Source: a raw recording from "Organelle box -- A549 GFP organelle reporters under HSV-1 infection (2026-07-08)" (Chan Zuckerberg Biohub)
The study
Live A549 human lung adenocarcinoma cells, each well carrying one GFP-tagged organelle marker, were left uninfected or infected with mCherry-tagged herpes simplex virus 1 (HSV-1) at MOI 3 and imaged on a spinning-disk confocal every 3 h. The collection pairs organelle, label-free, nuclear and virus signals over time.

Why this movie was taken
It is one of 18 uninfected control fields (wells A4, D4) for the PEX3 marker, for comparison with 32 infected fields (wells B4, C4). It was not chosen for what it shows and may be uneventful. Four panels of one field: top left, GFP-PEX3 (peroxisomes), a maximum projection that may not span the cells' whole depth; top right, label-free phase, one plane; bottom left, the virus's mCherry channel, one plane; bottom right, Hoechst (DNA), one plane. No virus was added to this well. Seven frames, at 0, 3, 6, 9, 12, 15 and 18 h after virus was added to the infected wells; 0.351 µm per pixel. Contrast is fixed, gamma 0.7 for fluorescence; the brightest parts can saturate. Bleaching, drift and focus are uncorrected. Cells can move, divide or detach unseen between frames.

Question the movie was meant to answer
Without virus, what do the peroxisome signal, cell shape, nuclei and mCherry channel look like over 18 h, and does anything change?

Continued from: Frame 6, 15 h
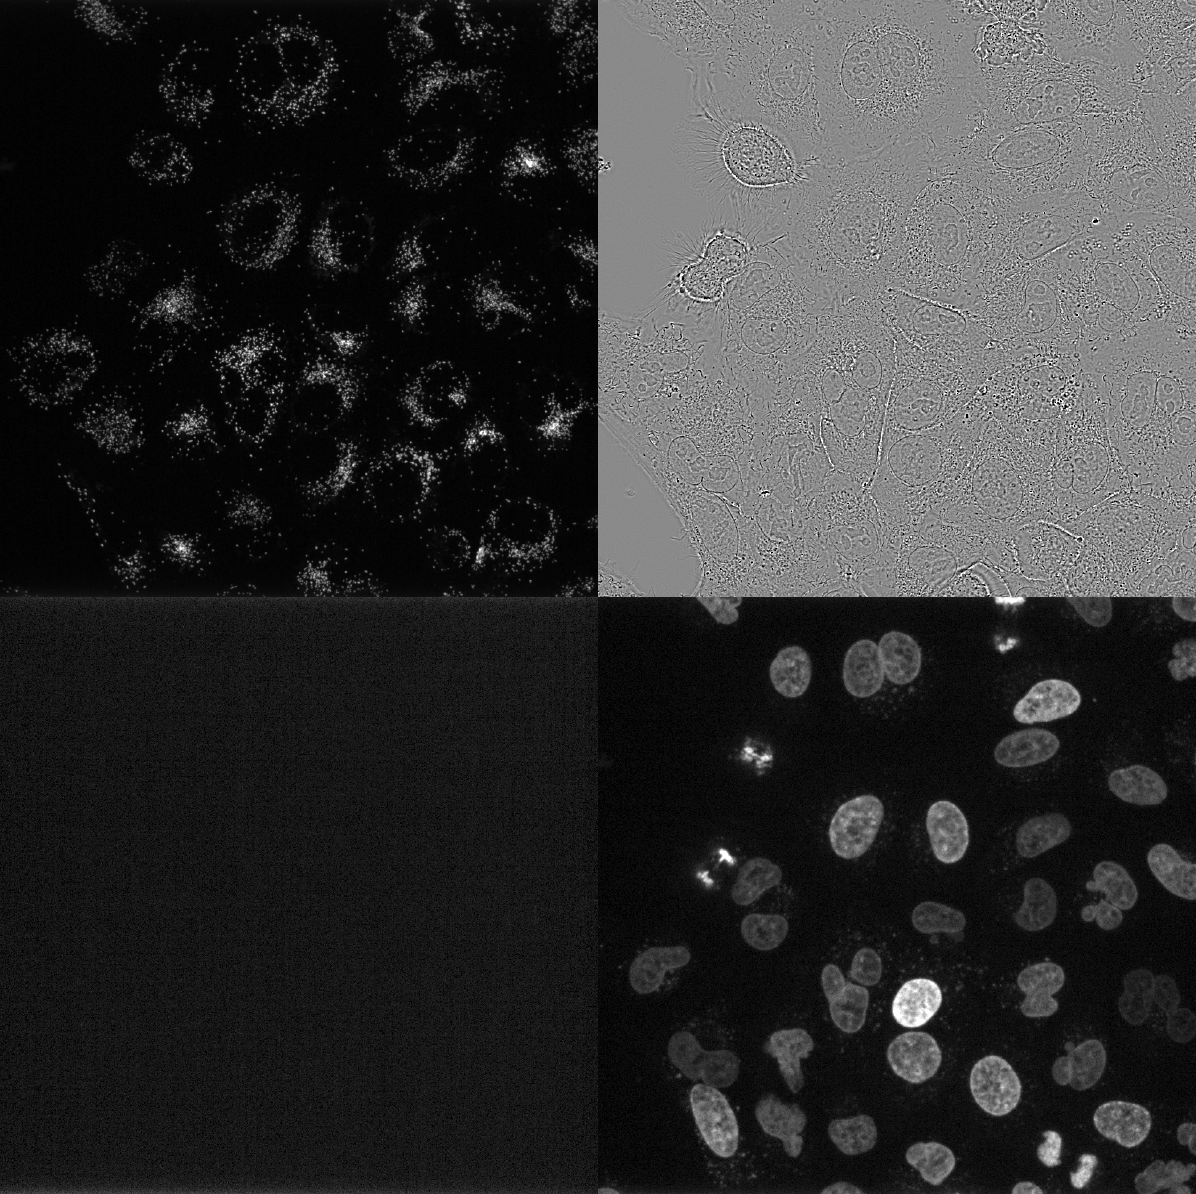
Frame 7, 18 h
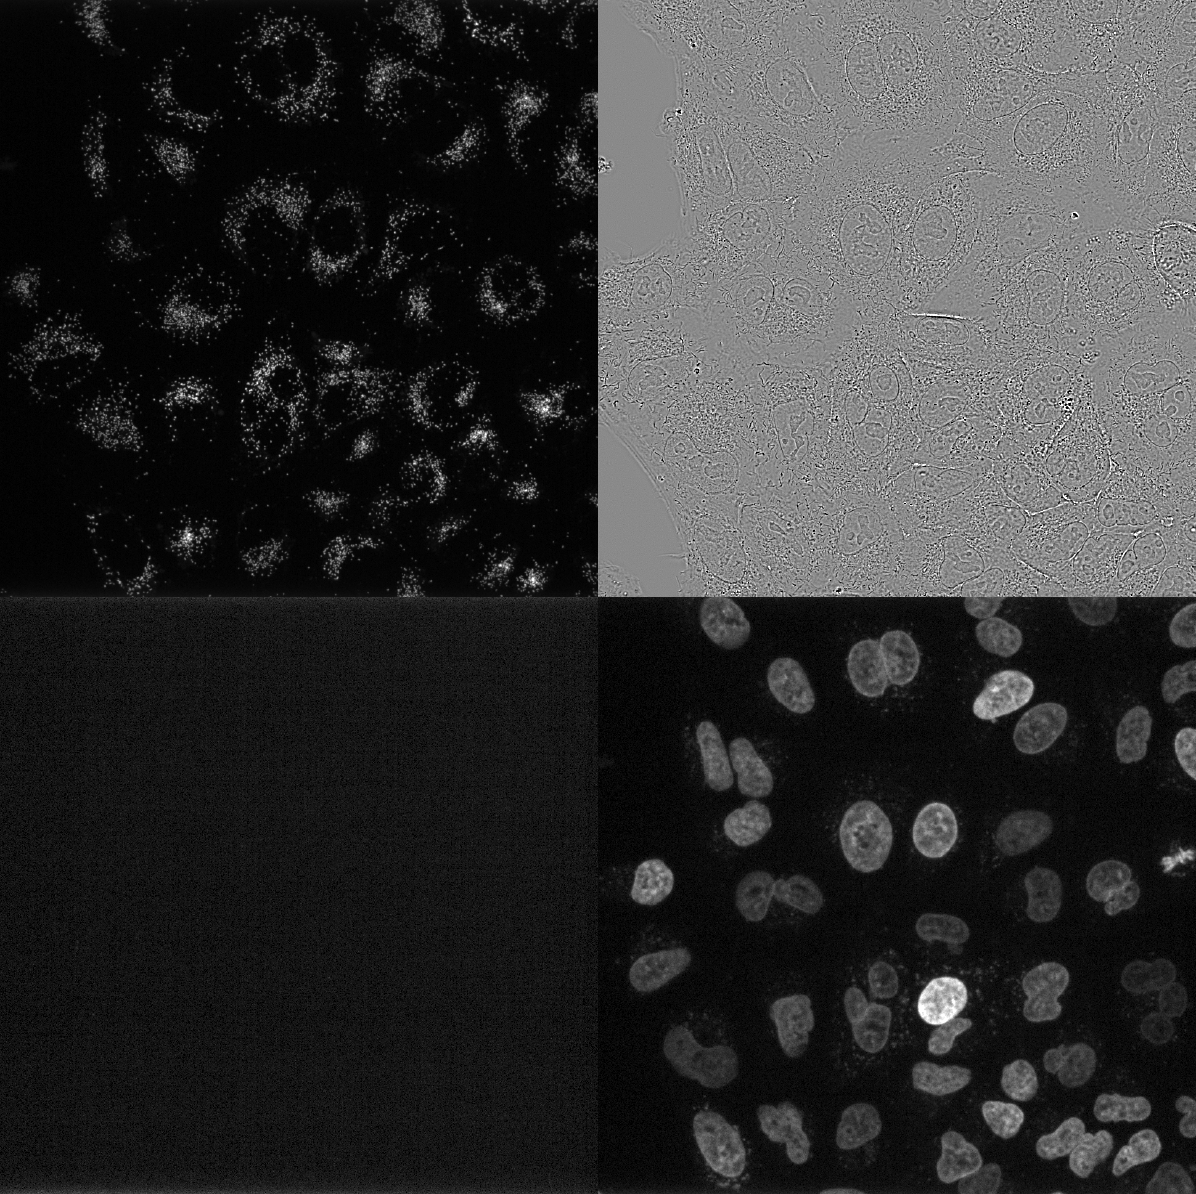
The mitotic cells caught at 15 h have completed division, and the sheet is reclaiming the space they vacated. The upper-left prometaphase cell has given two elongated, side-by-side nuclei, with peroxisomes banked on their outer sides, again fitting arrays inherited from opposite spindle poles. The anaphase cell below has probably yielded the two separated nuclei nearby, and the cells have flattened over the retraction-fibre area. The top-edge pair has also decondensed.

Toward the lower right, three large nuclei have apparently been replaced by pairs of smaller, irregular ones, implying unseen divisions. A cell at the right edge has newly rounded, its chromosomes in a ragged plate, probably late prometaphase or metaphase.

The mid-left paired nuclei now nearly touch over one shared peroxisome cloud, favouring a binucleate cell. The failed-division candidate keeps its multilobed nuclei and single cluster.

mCherry remains at background. Over 18 h, the uninfected baseline is thus proliferation: nuclei in the field rose from roughly 35 to 50. Resolved peroxisomes rose about in step, staying near 50 to 60 per nucleus, and their median distance from the nearest nucleus stayed near 2 µm. Peroxisomes thus rearrange cell by cell without a field-wide shift; true numbers are higher, because tight clusters merge.

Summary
These A549 cells proliferate and spread, while microtubules probably set where their GFP-PEX3 peroxisomes sit. At 0 h an open, subconfluent sheet already contained a prometaphase cell, recent daughter pairs and many lobed nuclei. By 3 h the daughters had flattened, their chromatin had decondensed and their peroxisomes had gathered at nuclear notches. The prometaphase cell probably failed cytokinesis: at 3 h a boundary and two peroxisome clusters separated its two pairs of nuclear lobes, but from 6 h the boundary was gone and one cluster lay between them. Neighbouring cells narrowed the central gap at 6 and 9 h and had closed it by 12 h. Division continued, with new daughters at 9 h, metaphase at 12 h, prometaphase and anaphase at 15 h, and re-spread daughters plus another mitotic cell at 18 h. Nuclei in the field rose from roughly 35 to 50. Mitotic peroxisomes dispersed around a sparse centre, then became banked or clustered in daughters. In interphase they shifted between tight clusters, arcs and rings. One rounded cell at 3 h, without visible DNA or peroxisomes, had been replaced by refractile remains at 6 h and was probably dying or detached.

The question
Yes, cells change without virus, mainly through growth and division. Peroxisomes stay punctate and mostly perinuclear; individual cells rearrange them, but resolved puncta stay near 50 to 60 per nucleus and about 2 µm from the nearest nucleus, with no steady field-wide shift. Cells round for mitosis, leave retraction fibres and flatten again, best shown at 12, 15 and 18 h. Nuclei range from oval to lobed from 0 h, so lobing alone does not indicate infection. mCherry stays at background in all seven frames, whereas one infected field viewed at the same contrast fills with it by 18 h. The movie answers clearly for mCherry and mitotic rounding, but only partly for peroxisomes: tight clusters merge, so counts are minimums, PEX3 amount is not calibrated, and three-hour gaps hide most divisions. One field also cannot represent all controls.

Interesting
1. Peroxisomes sit on the notched side of indented nuclei: the cluster lay within 60° of the main notch in 63% of 49 measurements here and in about half in two other control fields, against 33% by chance. How tightly they cluster follows nuclear size (rank correlation 0.60), not indentation once size is allowed for. Centrosomal microtubules may shape the notch and hold the cluster, while larger cells simply spread peroxisomes further. The placement is moderately convincing, because cells recur between frames; its cause is a guess. Centrosome and tubulin labels, with brief nocodazole or dynein inhibition, would test it.

2. The failed-division candidate went from two peroxisome clusters to one between 3 and 6 h and then kept its lobed nuclei to 18 h. A regressed furrow may produce lasting, non-dividing polyploid cells. Persistence is clear, failed cytokinesis likely, arrest unproven over 18 h. Imaging every few minutes with histone and membrane markers, plus DNA-content measurement, would test this.

3. Faint extranuclear Hoechst puncta around nuclei increased about threefold, from roughly 90 to 325 per field, and rose four- to fivefold in two other control fields. They could be mitochondrial DNA, dye in lysosomes, or mycoplasma. They are absent from cell-free areas and outpace the rise in nuclei, so the increase seems real, though focus is uncorrected and their identity unknown. Mitochondrial and lysosomal co-labelling, mycoplasma PCR and a control with delayed Hoechst addition would separate these.

